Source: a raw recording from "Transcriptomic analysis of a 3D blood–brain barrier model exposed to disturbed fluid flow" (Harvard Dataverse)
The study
The authors build a bifurcating channel in a collagen-based hydrogel, lined with human brain endothelial cells (hCMEC/D3) and surrounded by smooth muscle cells and astrocytes. They expose it to flow for 24 h and test how flow and the proteoglycan lumican affect the endothelium.

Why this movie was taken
It is one of a set of permeability recordings, one per stage position (assay inferred from channel and timing). From the file name, the endothelial cells carry lumican siRNA and 10 µg/mL lumican was added to the surrounding gel. After flow, the vessel is perfused with 4 kDa FITC-dextran at 10 µL/min. Grey is widefield dextran fluorescence; cells are unlabelled, and light from all depths is summed. 21 frames, 0 to 599 s, about 30 s apart, 3 s exposure; 4.88 µm per pixel, field 3.3 mm wide. Binned 3x3, fixed contrast, gamma 0.8, not registered, so whole-field shifts are likely device or stage movement. Unknown: delay from dye start to first frame, flow direction, which vessel, and whether this region had disturbed or fully developed flow.

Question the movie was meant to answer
How does dextran fluorescence inside the lumen and in the surrounding gel behave over about 10 min?

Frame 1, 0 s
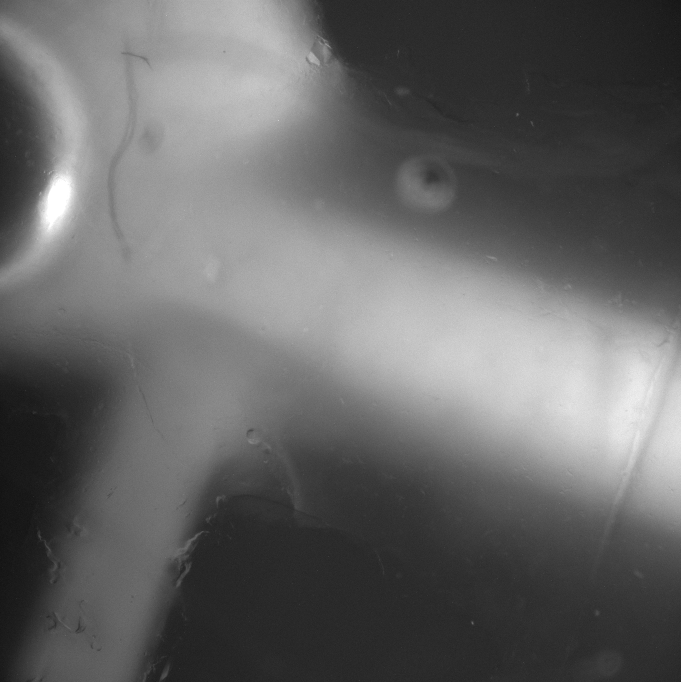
The system is a model brain vessel: a forked channel through collagen hydrogel, lined with hCMEC/D3 endothelial cells, with smooth muscle cells and astrocytes in the gel around it. In brain endothelium, tight junctions seal the gaps between cells, so a 4 kDa dextran, which has no dedicated carrier, should cross mainly by slow leakage between cells or through breaks in the lining. These endothelial cells received siRNA against lumican, a collagen-binding proteoglycan, while the gel was supplied with lumican from outside. The assay asks how well the lining holds dextran back. Once across, so small a tracer should diffuse a few hundred micrometres through collagen in 10 minutes, so a serious leak should be visible.

Dextran already fills the junction and its branches, so the first arrival was missed. The narrower branch meets dim gel at a fairly distinct margin, whereas the broad branch fades gradually into its surroundings. That halo may be dextran that has already escaped, or just light from a deep, rounded, out-of-focus lumen; one frame cannot separate them. The brighter broad branch may likewise hold a deeper dye column rather than more concentrated dextran. The dark, bright-rimmed disc beside the junction is probably a trapped air bubble, which could divert flow. The cells themselves are unlabelled, so barrier integrity must be inferred from the tracer.

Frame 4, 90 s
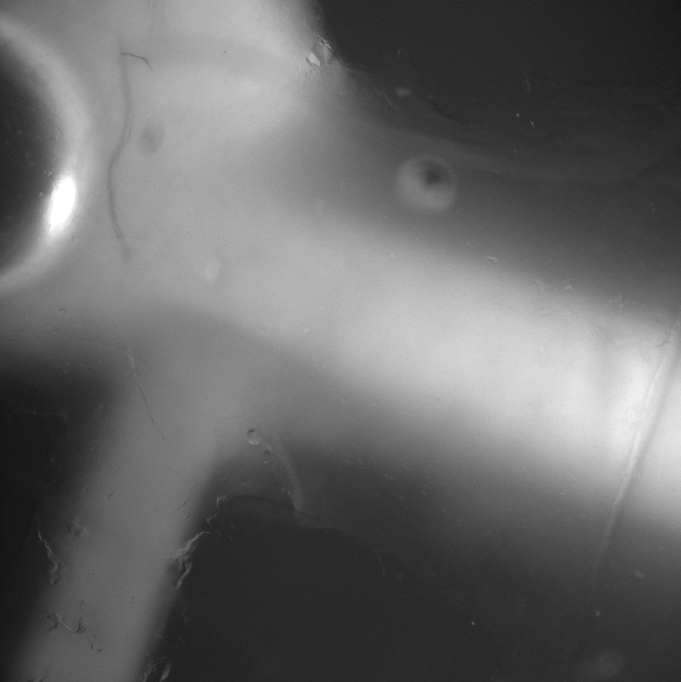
Dextran is probably leaving the broad branch and spreading into the gel on both sides. The gel flanking this branch and in the crotch beside the junction has brightened gradually over 90 s, while the lumen itself has changed little. A fixed out-of-focus halo would not grow this way, so leakage now looks more likely, although a small rise in lumen dye could add to it. A 4 kDa dextran should diffuse roughly 100-200 µm through loose collagen in this time, which fits the gentle, frontless spread; pressure-driven seepage may help.

The gel beside the narrow branch stays dim and its margin holds, so the barrier there appears tighter, or less dextran reaches it. Whether tracer passes between cells or through gaps in the lining cannot be told, and one movie cannot tie it to lumican loss.

The presumed bubble's rim has advanced slightly into the junction while neighbouring landmarks stayed put, so it is expanding or being pushed, perhaps altering local flow.

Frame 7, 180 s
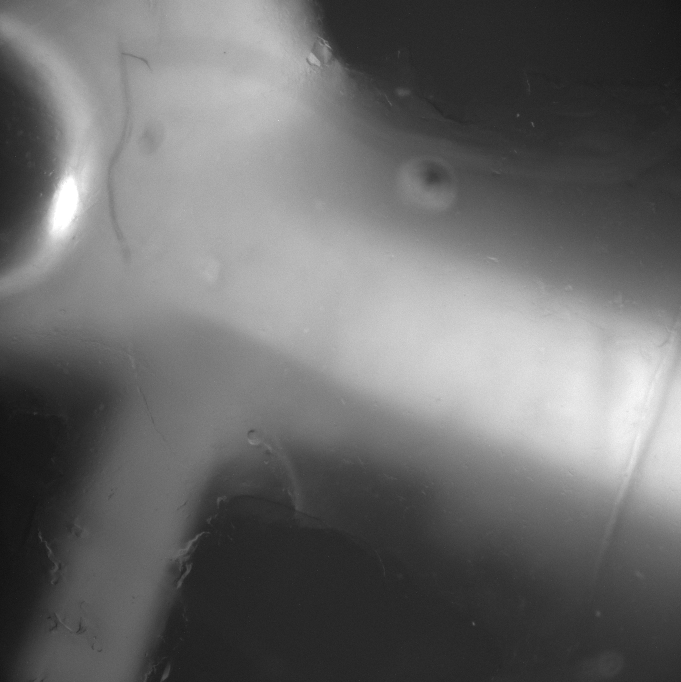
The streams at the junction have probably just rearranged. The narrow branch held steady to 120 s, then dimmed in one step by 150 s, about 10% at its mouth and 5% farther along. Over the same 30 s dextran rose in the arm of the junction between the presumed bubble and the narrow branch, and in a thin strip along the broad branch's crotch-side edge. The boundary across the narrow branch's mouth became crisper and moved slightly toward that branch, and the new pattern persists at 180 s. At 10 µL/min flow should be laminar, so dye-rich and dye-poor streams can run side by side and mix only by diffusion. So sudden a step argues against photobleaching and suggests a changed flow split, perhaps influenced by the presumed bubble, which is still edging in.

The gel on both flanks of the broad branch keeps gaining dextran without any such step, most strongly in the notch between this branch and the third channel of the junction. Steady gain while the lumen streams jump favours leakage. The narrow branch still holds dye and its flanks have not brightened, so a slower leak there remains possible.

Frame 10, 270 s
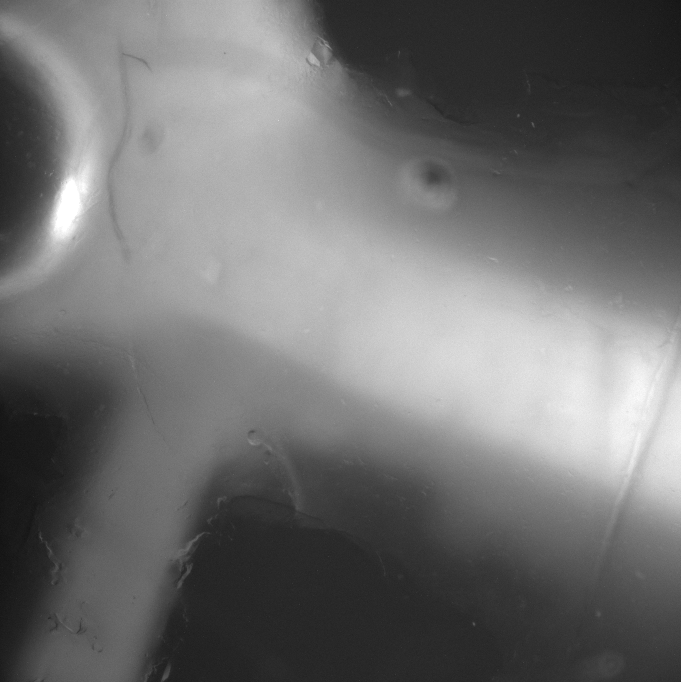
Dextran keeps leaving the broad branch on both sides. The gel around the round inclusion gains about 9% in 90 s and the gel farther along the crotch side about 15%, while the broad lumen gains only 2-3%. A contour of equal brightness moves outward roughly 50 µm on each flank, well within what a 4 kDa dextran can diffuse through collagen in that time. The steepest part of each lumen margin stays in place, so a stream sliding sideways would not explain gain on both sides. The spread is not limitless: in the crotch it stops at a sharp outline beyond which the field stays as dark as at 0 s.

The narrow branch has stopped dimming and is slowly regaining dextran, about 4% since 180 s, so some dye is reaching it again. The gel beside it is only just beginning to brighten. The boundary at its mouth stays in place and barely blurs, which favours flow renewing it. The third channel holds constant, so neither bleaching nor a general rise in dye supply is evident.

The presumed bubble edges farther into the junction and may still be altering the flow split.

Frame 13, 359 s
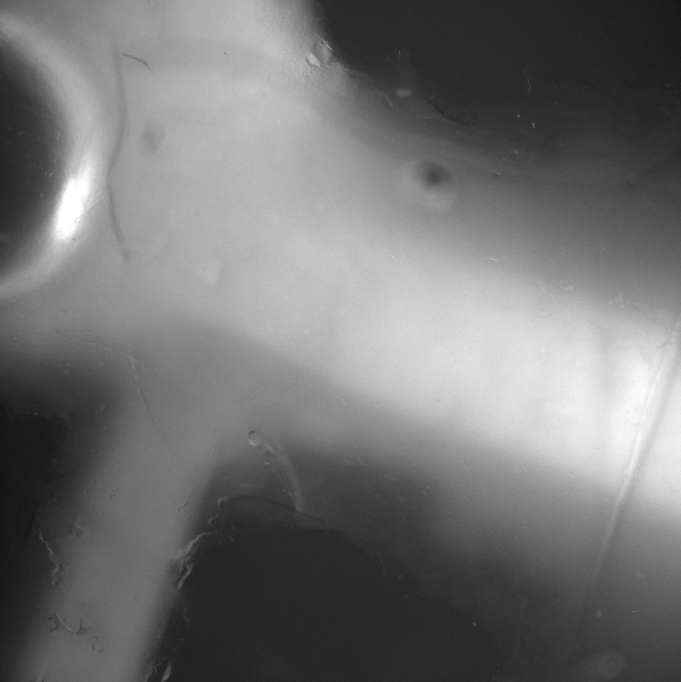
Dextran is still accumulating beside the broad branch, on both flanks. The gel around the round inclusion has brightened enough that the inclusion's pale rim stands out less, and the gel on the crotch side, farther from the junction, gains about 15% over these 90 s. The broad lumen itself brightens by only 2-3%, part of which may be escaped dextran above and below it. An out-of-focus halo of the lumen should grow only in proportion to the lumen, so continuing leakage followed by diffusion through collagen fits better.

The narrow branch gains about 5%, and the gel along both its sides now brightens too. Leakage has therefore probably become detectable there, later and more weakly than beside the broad branch. The boundary across its mouth stays in place but is slightly softer.

The presumed bubble's rim advances a little more. The upper part of the thin fibre beside it swings about 25 µm toward the bubble while its lower end and nearby gel landmarks hold still. A bubble pushing the fibre would move it the other way, so fluid drag or a loosened attachment is more likely.

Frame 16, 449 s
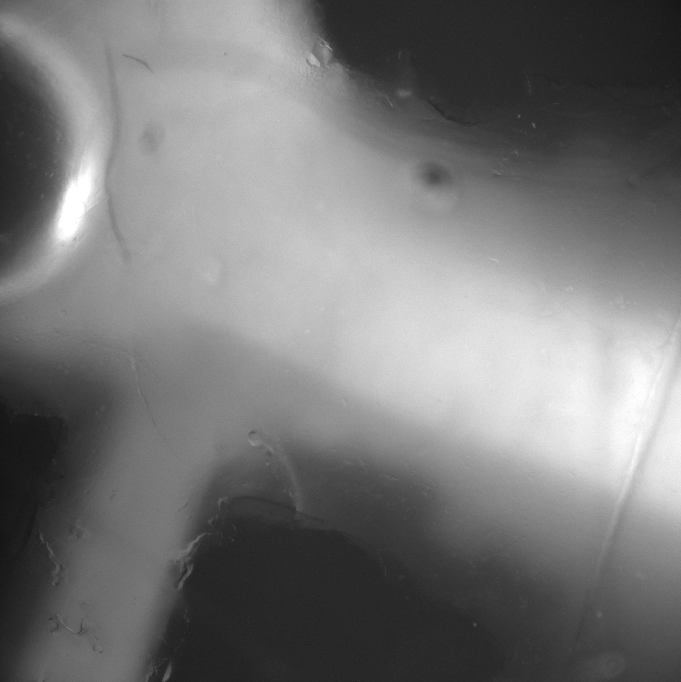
Dextran is still spreading outward from the broad branch on both sides. The gel around the round inclusion brightens until the inclusion's pale rim nearly merges with it, and on the crotch side the gel gains about 15% farther from the junction. A contour of equal brightness again moves outward by roughly 50-75 µm on each flank, while the steep part of the crotch-side lumen margin holds its place. Spread in both directions is not what a dextran-rich stream drifting sideways would produce, so continued leakage and diffusion through collagen remain the better reading.

The broad lumen gains another 2-3% and the narrow branch about 5%, with the gel along the narrow branch brightening as well. The third channel stays constant, so the dye supply has probably not risen as a whole; dextran that has escaped above and below the branches may account for some of the gain. The contrast at the narrow branch's mouth persists, consistent with flow still keeping the streams apart.

The fibre's upper part swings about another 25 µm toward the presumed bubble by 389 s and then rests. That was a brief event rather than a sign of continuing flow change. The bubble edges forward only slightly.

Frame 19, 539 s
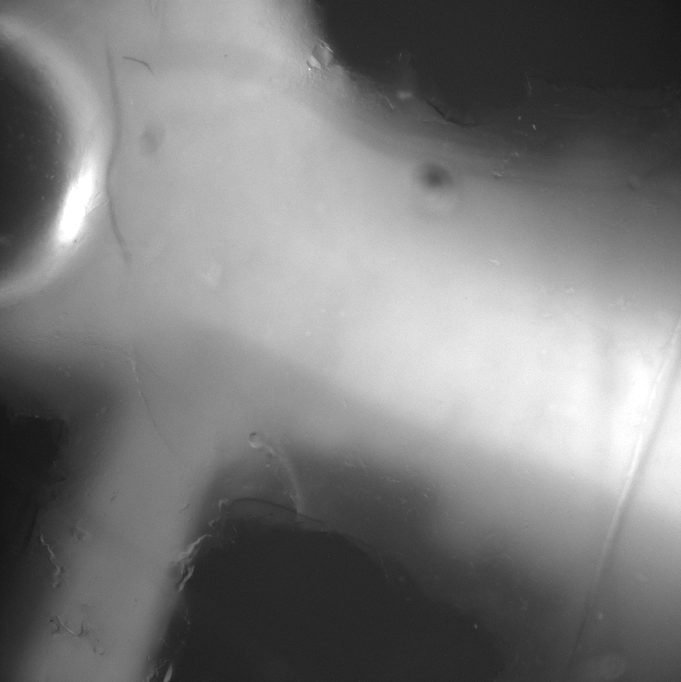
Dextran keeps accumulating in the gel on both flanks of the broad branch, with no sudden new breach. Over these 90 s the light spreads farther past the round inclusion, while the crotch side gains about 14% farther from the junction and does not draw in. The broad lumen also brightens by nearly 3%, too little to explain gel gains of this size by out-of-focus lumen light alone. Slow leakage followed by diffusion through collagen therefore fits better than a stream leaning toward one wall.

The narrow branch gains about 6%, its fastest rise so far, and the gel on both its sides brightens with it. Its endothelium is now being tested, and it probably leaks too, although the rising dye inside it contributes some of that light. The boundary across its mouth stays in place but is less crisp, so diffusion or escaped dextran may be blurring it faster than flow renews it.

The fibre rests, and the presumed bubble moves hardly more than the roughly 10 µm shift shared by the gel landmarks. Flow around the junction may be close to steady. That shared drift was too small earlier to account for most of the bubble's previous advance.

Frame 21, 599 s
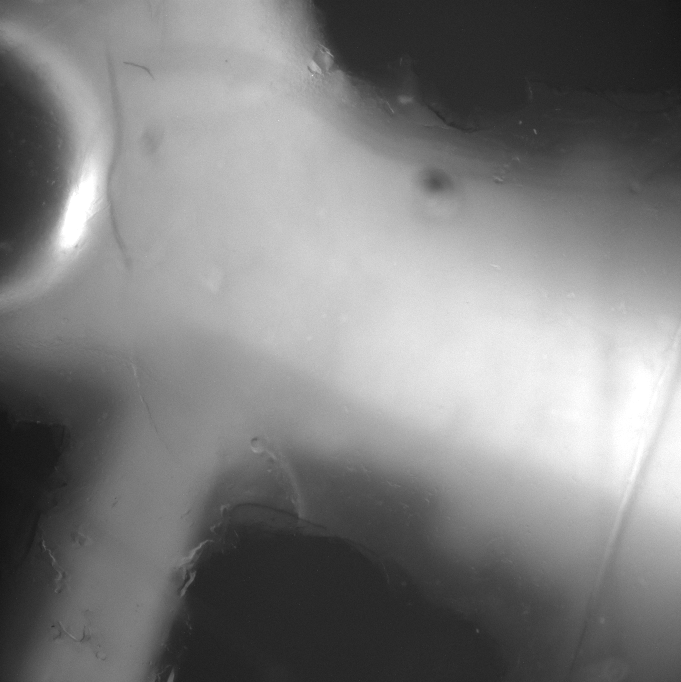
The system ends with dextran still accumulating outside the broad branch, so the tracer distribution has not reached a steady state. In this last minute the gel on both flanks brightens by about 7-9%, the broad lumen by about 2% and the narrow branch by about 4%, with no sudden breach. The whole device slips about 25 µm. The broad branch's crotch-side margin moves with it, and relative to the gel its light keeps spreading outward. The boundary at the narrow branch's mouth persists but is softer.

Over ten minutes the gain on both flanks, far larger in proportion than the lumen's, is the best sign that tracer crossed the endothelium. Lateral drift of a stream would not feed both sides. The third channel stayed constant, which argues against bleaching or a general rise in dye supply. The gel along the narrow branch brightened only in the second half, after its dye began to recover, so its barrier may be tighter or its dose lower.

Light is summed over depth and the cells are unlabelled, so this remains an inference, and whether tracer passed between cells or through gaps stays open. Any effect of lumican siRNA or added lumican needs matched controls.

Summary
The system is a brain-vessel model in which hCMEC/D3 endothelium should hold 4 kDa dextran inside a perfused channel, chiefly by sealing the gaps between cells. As monolayers these cells form only a moderately restrictive barrier, with low claudin-5 [PMC7449095]. Dextran that escapes should spread through the collagen by diffusion and perhaps seepage.

At 0 s dextran already filled the junction and its branches. From the first 90 s the gel on both flanks of the broad branch gained dextran, fastest in the notch between it and the third channel. Between 120 and 150 s the narrow branch dimmed in one step and the boundary at its mouth sharpened, probably because the flow split changed. From about 210 s the narrow branch slowly regained dextran and ended brighter than it began; the gel beside it brightened from about 240-270 s. The fixed, sharp limits of the bright gel area were present from the start. At 599 s both flanks were still brightening, the mouth boundary was softer, and no sudden breach had occurred.

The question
Partly answered. Light over the broad branch rises steadily by about 17-21% in ten minutes. The narrow branch is flat to 120 s, falls about 5%, then rises to 15-30% above its start. The third channel stays constant, so bleaching or a general rise in dye supply is unlikely.

The gel around the round inclusion gains about two thirds, and gel farther along the crotch side more than doubles. A contour of equal brightness moves outward roughly 300-400 µm on the inclusion side and 200-300 µm on the crotch side. The other stage position of this device shows a straight channel brightening along both flanks in the same way.

Slow escape across the endothelium followed by diffusion fits this best. Scattered lumen light should grow only in proportion to the lumen, and a sideways stream would not feed both flanks. The true wall position and depth are still unknown, so no reliable permeability, and no lumican effect, can be taken from this movie alone.

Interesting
1. Dextran spread stops at sharp edges in the crotch and beyond the inclusion; the darkness past them does not change in ten minutes. These are probably gel or device limits, and another vessel in the dataset (lumican siRNA) has similar ones; dense collagen or a true channel wall is possible. I am confident of the edges but not of their cause. Confocal stacks with CD31 staining and collagen reflectance would locate the wall.

2. Dye-rich and dye-poor streams seem to meet at the narrow branch's mouth, and their pattern switched within 30 s (120-150 s), so neighbouring endothelium may receive different and changing doses of solute. The switch is clear; a flow cause is likely, since lumen depth could mimic the static contrast but not the step. Tracer beads, or stopping flow to see whether the boundary blurs, would test this.

3. The presumed bubble's rim advances roughly 50-90 µm after allowing for drift, mostly before 450 s. Separately, the fibre's upper part swings about 50 µm toward it between 329 and 389 s. Bubble growth may redirect flow and change shear on the endothelium, but the stream switch and the fibre swing happen at different times. The motion is clear; the cause is a guess. Degassed medium, bead velocimetry and pressure recording would test it.

